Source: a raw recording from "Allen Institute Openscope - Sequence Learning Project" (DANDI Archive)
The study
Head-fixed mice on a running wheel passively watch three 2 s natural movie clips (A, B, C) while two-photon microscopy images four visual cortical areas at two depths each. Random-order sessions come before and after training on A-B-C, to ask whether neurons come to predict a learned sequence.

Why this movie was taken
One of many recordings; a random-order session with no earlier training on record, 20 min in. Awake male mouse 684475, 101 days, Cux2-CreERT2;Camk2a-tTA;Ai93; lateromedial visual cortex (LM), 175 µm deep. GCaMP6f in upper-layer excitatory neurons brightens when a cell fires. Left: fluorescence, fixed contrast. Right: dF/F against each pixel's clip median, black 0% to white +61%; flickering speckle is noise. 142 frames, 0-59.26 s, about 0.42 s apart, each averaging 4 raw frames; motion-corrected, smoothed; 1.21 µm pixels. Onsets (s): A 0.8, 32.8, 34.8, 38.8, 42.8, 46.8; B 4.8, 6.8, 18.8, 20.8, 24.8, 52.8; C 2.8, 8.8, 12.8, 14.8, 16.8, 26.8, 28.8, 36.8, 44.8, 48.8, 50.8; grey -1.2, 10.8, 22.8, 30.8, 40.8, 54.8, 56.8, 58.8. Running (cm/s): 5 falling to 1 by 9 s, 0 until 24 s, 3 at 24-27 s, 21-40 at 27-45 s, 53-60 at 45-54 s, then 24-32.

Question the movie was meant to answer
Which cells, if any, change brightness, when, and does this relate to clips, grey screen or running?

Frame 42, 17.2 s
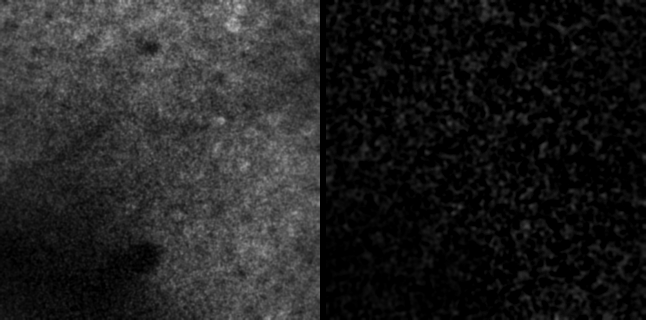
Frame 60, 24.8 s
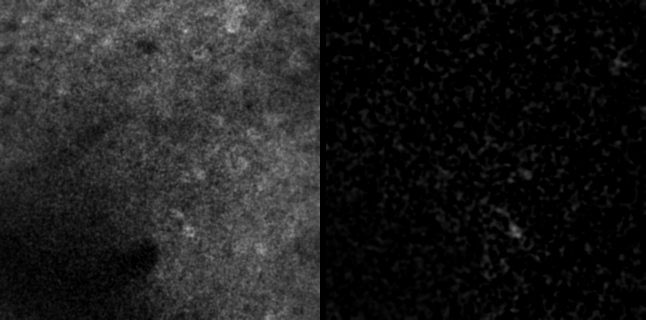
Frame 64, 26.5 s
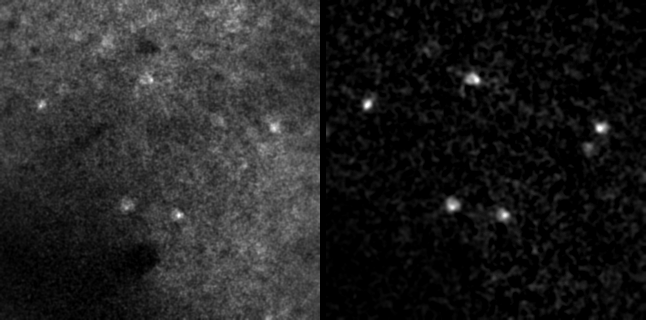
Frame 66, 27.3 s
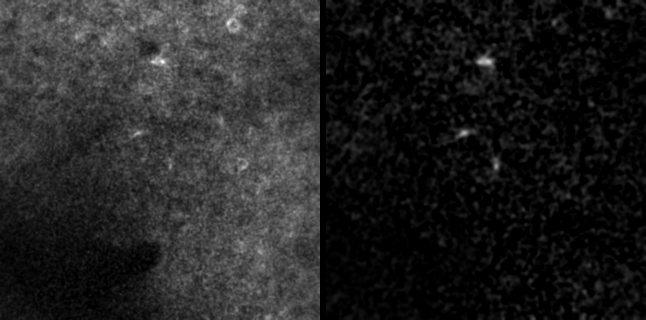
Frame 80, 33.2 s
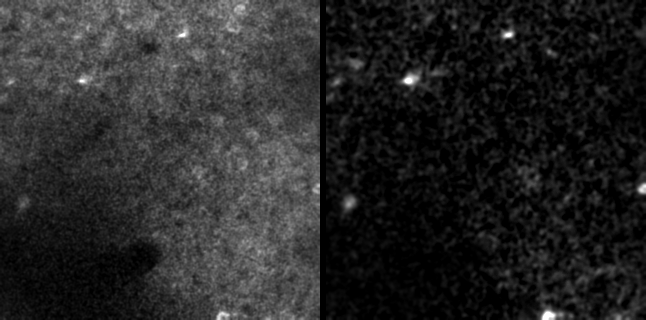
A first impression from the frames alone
One LM neuron is active in several grey periods, including when the rest of the population is nearly silent. The notes identify this cell late in grey at 42.4 s and 58.4-59.3 s. The sheets also show a faint patch at what looks like the same place at 11.8 s (1.0 s into grey) and at 24.8 s (end of the next grey, in a frame that overlaps the onset of B). If all four are one cell, it fires in several of the movie's grey periods, whether the mouse is still or running, while its neighbours are quiet. It could be a grey- or luminance-preferring cell, a cell released from surround suppression, or one whose firing builds up with time since the last clip. Random order makes anticipation of a particular clip unlikely, but 2 s timing could still be learned within a session. The two added patches are weak, and a faint signal near the same place at 43.7 s, in A, may mean it is not exclusive to grey.

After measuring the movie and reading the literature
One visual-cortex cell, four events around blank screens
In one minute of recording, one nerve cell in a mouse's visual cortex lit up four times, three times during a blank grey screen and once as grey gave way to a film clip, but four events in one cell are too few to show that it prefers grey.

Two things limit this finding. The trace over the whole session, which would decide it, is not available here; and across the 71 cells detected in this field, one cell with this pattern is not significantly more than chance (P 0.06-0.42 by criterion).

Within that limit the observation is sound. One upper-right LM cell has four events. Three start inside grey (11.8, 42.0 and 58.4 s); the fourth, weak, falls on the border between grey and clip B at 24.8 s. It has an onset in 0 of 23 clip slots, or 1 of 23 if the border event is given to B. All four share a footprint, whichever large event supplies the template. The 43.7 s signal that worried the first reader is a neighbour about 8 px away. A z 2.7 bump at 47.9 s in the raw trace coincides with that neighbour's peak, and I attribute it to bleed. Weak events are no easier to detect in grey: noise is equal and injected events are found equally often. Averaging and smoothing cannot create the events, but they blur the border event's onset.

Does the cell prefer grey? Tested alone, P is 0.002 if the border event counts as grey and 0.043 if it does not (circular shift 0.014 and 0.056). The cell was chosen after looking, it skips the 30.8 and 54.8 s slots, and its delays from the start of grey range from under 1 s to about 3.6 s, so it is not a plain grey-onset response. The rest of the field is quiet, but no quieter than in other grey frames. The larger events came during running; four events cannot separate running from grey.

Other movies set the scale. In one AM movie three of 46 cells fire in 5 of 6 grey slots each, so dependable grey cells exist and the method finds them. PM and V1 had none, and the LM field at day 109 one, as expected by chance (P 0.29). At the matched LM patch eight days later there was no event, which is inconclusive because the soma may have left the plane.

I infer, without a test of mechanism, a sparse layer 2/3 neuron more likely to fire without contrast (50%), with coincidence close behind (37%). The nearest known paper I opened, PMC7591255, documents low-contrast-preferring layer 2/3 pyramidal cells in V1 with the same driver line and indicator. What would be left as new is a single possible LM example under natural clips. The record does not report it, and no source paper was found.

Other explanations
Shares add to 100% with the 50% above; all causes are inferred.

1. Coincidence: a sparse cell whose events fell around grey (22% of frames). 37%. For: field-wide P 0.06-0.42, skipped grey slots, no repeat. Against: single-cell P 0.002-0.056.

2. Grey-onset or luminance OFF response. 3%. For: AM cells first pass threshold mostly 0.3-1.1 s after grey onset. Against: here about 0.6-1, 2, 1.2 and 3.6 s from the start of grey, with skipped slots.

3. Build-up since the last clip, or learned 2 s timing. 3%. For: late events at 42 and 58 s. Against: early event at 11.8 s, nothing late in 30.8-32.8 s. Not testable with four events.

4. Running or arousal alone. 5%. For: the two large events come at about 24-32 cm/s, the two small ones at rest or near running onset. Against: no event in clips at 27-41 and 45-54 s of running. Pupil and eye position are not available.

5. Neighbour bleed or mixed cells. 1%. Footprints separate with either template.

6. Processing, motion or focus. 1%. In-plane shift at most 0.1 px at event frames. Field brightness is lower in grey (55.0 against 58.8 display units), so I asked whether weak events are easier to detect there: trace noise is equal (sd 3.23 and 3.28), and an injected z 3.1 or 4.3 event is found equally often in clip and grey (73% and 100% in both). Averaging four raw frames and smoothing cannot make four events at one place, but blurs onset by up to 0.42 s, which is why the 24.8 s event is ambiguous. Axial motion was not measured. The one-minute excerpt could have produced the apparent preference by sampling; that is rival 1.

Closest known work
Nearest, PMC7591255 (opened in passages): Cux2 layer 2/3 pyramidal cells with GCaMP6f in V1, 2 s gratings and grey blanks. It tests each cell for suppression by contrast relative to blank, and reports a larger low-contrast-preferring population in layer 2/3 than in deeper layers, with responses to low contrast enhanced by running. Same: Cre line, indicator, 2 s stimuli, awake running mice, layer 2/3 cells favouring low contrast. Differs: V1 gratings and many trials. Left as new: only a possible LM example with natural clips, from four events.

PMC13648356 (opened in passages): some mouse V1 neurons without reliable visual responses are more predictable from other neurons under grey screen than under stimuli. Same: grey-screen activity in cells not visually reliable. Differs: V1, 30 min of grey or black, population prediction.

PMC8376248 (abstract only): less than half of layer 2/3 neurons stay active between any two sessions; bears on the silence 8 days later.

PMC5946730 and PMC5030095 (abstracts only): locomotion with and without visual stimulation in V1.

PMC5289925 (opened with search words, no match): not used.

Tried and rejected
43.7 s signal as the same cell: rejected, a neighbour about 8 px away.

A general grey-active population in this LM field: rejected. 10% of event onsets fall in grey against 22% of time; all-grey cells are no more frequent than shuffled labels give.

'Rest nearly silent' as a special state: not supported; event frames in grey are no quieter than other grey frames (1.9 against 1.4 active cells).

Detection bias towards grey: tested by injection, none found.

Template circularity: tested with a template from a different event, same four events.

Placebo grey labels on the training movie: no all-grey cell, but only 11 cells qualify.

Day-109 LM as a persistence test: the field registers (whole field r 0.81, patch r 0.92), and 18 of 67 active cells have an active partner within 6 px against about 4% by chance. Neither this cell nor its neighbour shows an event, so focal plane cannot be excluded; inconclusive.

Positive control: the detector finds AM grey cells. All four skip the 22.9 s grey, and two also have a clip event; not pursued.

